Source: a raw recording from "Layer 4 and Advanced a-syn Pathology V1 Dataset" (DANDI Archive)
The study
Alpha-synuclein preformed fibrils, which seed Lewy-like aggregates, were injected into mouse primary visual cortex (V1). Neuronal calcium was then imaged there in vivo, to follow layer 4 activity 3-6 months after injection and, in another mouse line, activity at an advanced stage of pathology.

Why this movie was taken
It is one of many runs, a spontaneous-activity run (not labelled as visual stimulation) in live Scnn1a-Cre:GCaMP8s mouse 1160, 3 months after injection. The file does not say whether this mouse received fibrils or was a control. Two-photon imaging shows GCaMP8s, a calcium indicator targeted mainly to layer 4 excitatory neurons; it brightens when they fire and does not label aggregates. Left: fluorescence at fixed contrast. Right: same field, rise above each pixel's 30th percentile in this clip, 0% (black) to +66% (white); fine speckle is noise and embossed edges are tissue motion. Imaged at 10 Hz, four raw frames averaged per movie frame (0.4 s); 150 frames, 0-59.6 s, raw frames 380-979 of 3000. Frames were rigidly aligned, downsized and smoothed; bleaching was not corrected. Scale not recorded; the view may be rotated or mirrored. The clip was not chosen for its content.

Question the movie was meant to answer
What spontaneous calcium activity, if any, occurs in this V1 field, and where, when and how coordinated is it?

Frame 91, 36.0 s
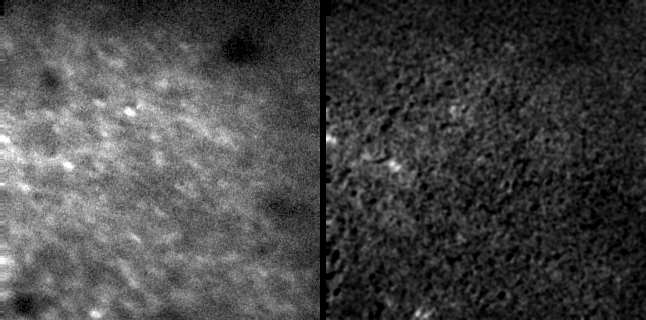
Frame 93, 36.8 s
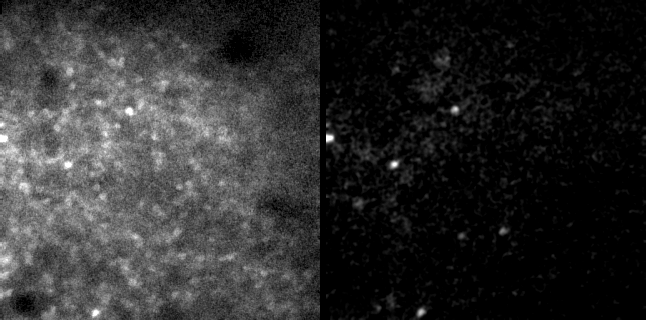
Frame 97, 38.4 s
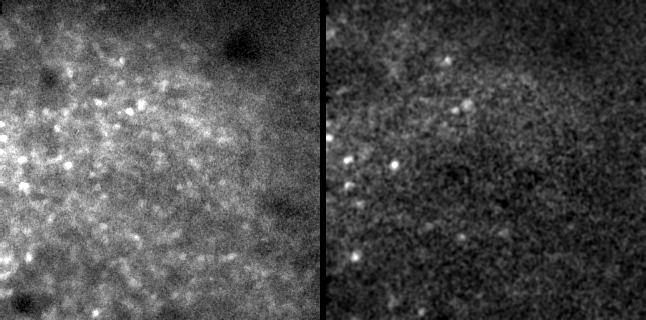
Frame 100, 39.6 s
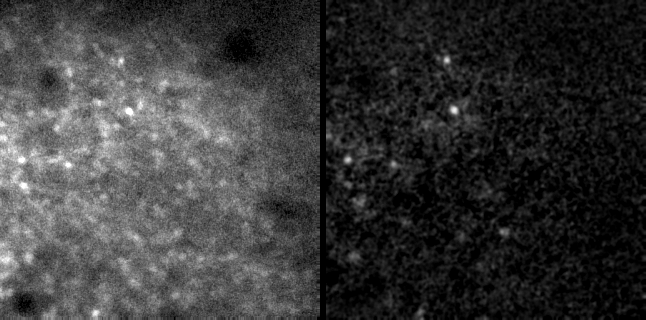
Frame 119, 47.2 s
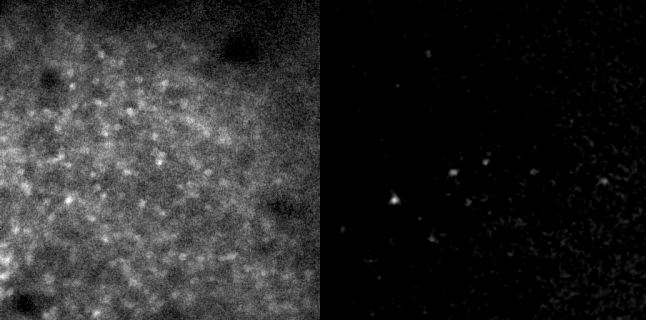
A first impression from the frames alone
The same constellation of separated neurons returns in three bouts. Seen: by position, the three cells standing out at 30.4-34.0 s (left-of-centre strong, upper-right neighbour clear, central weak) look like the same three that stand out at 47.2-52.4 s and again at 55.6-57.6 s. Between the first two bouts, at about 36-42 s, different cells are active. The far-right neuron, most of the field away, joins the second and third bouts. The notes gave the cells different names in different bouts and did not link them. Inference: this could be a recurring ensemble sharing thalamic or recurrent input, with variable strength and membership. Ensemble reactivation is known in V1; whether it holds here, in layer 4 near possible pathology, is open. Three bouts in one minute could still be chance reuse of a few very active cells.

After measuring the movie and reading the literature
Same scattered visual-cortex neurons fire together again
In one minute of recording from a mouse's visual cortex, the same five scattered neurons (two of them only weakly the first time) brightened together in two separate episodes lasting seconds; in another recording of the same tissue they rose together once more, unequally.

Two limits come first. The decisive test, whether these cells co-fire through all 3000 frames more than their activity predicts, could not be run: one minute per recording was available. And no running, pupil or wakefulness record exists, so the cause is untested.

Cortical neurons often fire in recurring groups without a stimulus. The first reader suspected such a group here. The pixels support the core of it. Five of five followed cells, up to about two thirds of the field apart, rise in each of two separate episodes (28-35 s and from 44 s on), and none does in between, at 36.5-42 s. Two of the five barely pass in the first episode. The reader's third bout is a re-rise from a dip in which all five are still elevated, with many other cells joining: 32 of 191 active, against 15 in each earlier bout.

Is this more than chance? Using the first 42 s only, the left cell's three best partners among 190 were the other three named cells, and they ranked 1st, 2nd and 7th afterwards. But the group was noticed because it returned. Of 79 equally tight early groups, 14 kept a correlation of at least 0.5 and only 2, this one included, at least 0.8. Against equally active cells its rank is marginal: 1 of 35, 74 of 1365, 445 of 12,650.

rec_16239010 shows the same field, displaced. There the five cells co-rise in one event at 53-60 s, strongly in three, weakly in the far-right and least in the left. This gives p about 0.004 overall, but outside the event nothing remains (p 0.29). So the repeat is one event, not an established ensemble. The field as a whole is firmer: pair correlations carry over between recordings (r=0.32 over 152 mapped cells; 0.30 without the five; 0.22 without the late event) and vanish when the map is misplaced.

Focus change is unlikely but not perfectly excluded: the group correlates -0.48 with image sharpness, yet survives its removal, and the cells rise in different orders. Frame averaging cannot link distant cells; the short excerpt could make chance overlap look like recurrence.

I put 75% on a real co-active group that returned, and about 50% on a lasting ensemble. Shared input, recurrent wiring and behavioural state all remain open, and nothing can be said about alpha-synuclein. Stable spontaneous ensembles are known in layer 2/3 of visual cortex (PMC8376248); only the nominal layer 4 setting is left as new. No source paper was found.

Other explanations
1. Chance reuse of a few very active, slow cells (about 20%). For: 2 separate episodes; marginal activity-matched ranks; only 2 of 79 equally tight early groups stayed as tight; the second recording gives 1 event. Against: silence at 0-27 and 36-42 s, shift tests 0 of 5000, single-event repeat at p 0.0002 within 52-59.6 s (window chosen after seeing it).
2. Behavioural state recruiting a tuned subset (about 40% as the CAUSE of real co-activity; not exclusive). For: 32 cells join late, no behaviour recorded. Against a purely global signal: core versus field mean r=-0.04, structure survives removing the population mean.
3. Axial motion (about 5%). For: core trace correlates -0.48 with frame sharpness; some cells anti-correlate to -0.83. Against: background similarity between bout and quiet frames 0.957-0.969 against 0.971 quiet to quiet, a small difference; rise order differs (C first, then A first); r 0.55-0.92 remains after regressing focus and brightness. The background measure was not calibrated on a known axial shift.
4. Neuropil, scaling (about 1%): r unchanged for coefficients 0-1.
5. Fibril pathology: cannot be tested.

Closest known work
Nearest: PMC8376248 (passages read): spontaneous ensembles in awake mouse visual cortex layer 2/3, circular-shift surrogates, tracked up to 46 days, over half stable, others transient. Same: scattered groups that recur with variable membership. Left as new: only the nominal layer 4 setting in a fibril-study mouse, with far less data.
PMC6737089 (passages read): ongoing ensembles and heavy-tailed pair correlations in layer 4 of awake auditory cortex. Differs: avalanche statistics, not the same cells returning.
PMC13648356 (passages read): L4 and L2/3 V1 spontaneous activity mutually predictable. Differs: no recurring ensembles in passages read.
PMC8643497 (passages read): fibril-seeded mice, S1 layer 2/3; pair correlations rise during whisking, not at rest. Differs: area, layer, no recurrence.
PMC4338011 and PMC11015011: search abstracts only, not opened.

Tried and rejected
Neuropil, global brightness and focus as full explanations. Three separate bouts: rejected, 5 of 5 cells still elevated in the dip. Strong cross-recording replication of this group: rejected, it rests on one event. Wide membership: rejected, core-linked cells (r over 0.7-0.8) transfer at p 0.03-0.05 after nuisance and population-mean removal. Mapping: 71 of 152 mapped cells match a detected cell, against 14-20 with misplaced maps, so real but incomplete; depth may differ. Order and interval of the two recordings are not stated. Processing: averaging four frames cannot join distant cells, but lengthens slow signals; the display's dF/F baseline comes from the clip, so I used the left panel with its own baselines (8-bit, gamma inverted); rigid alignment leaves at most 0.5 px; excerpting to 60 s could make chance overlap look like recurrence, and this is not excluded. rec_16238934 not opened. Pair structure is also stable between halves in the 3 other fields, more weakly (r 0.07-0.20).

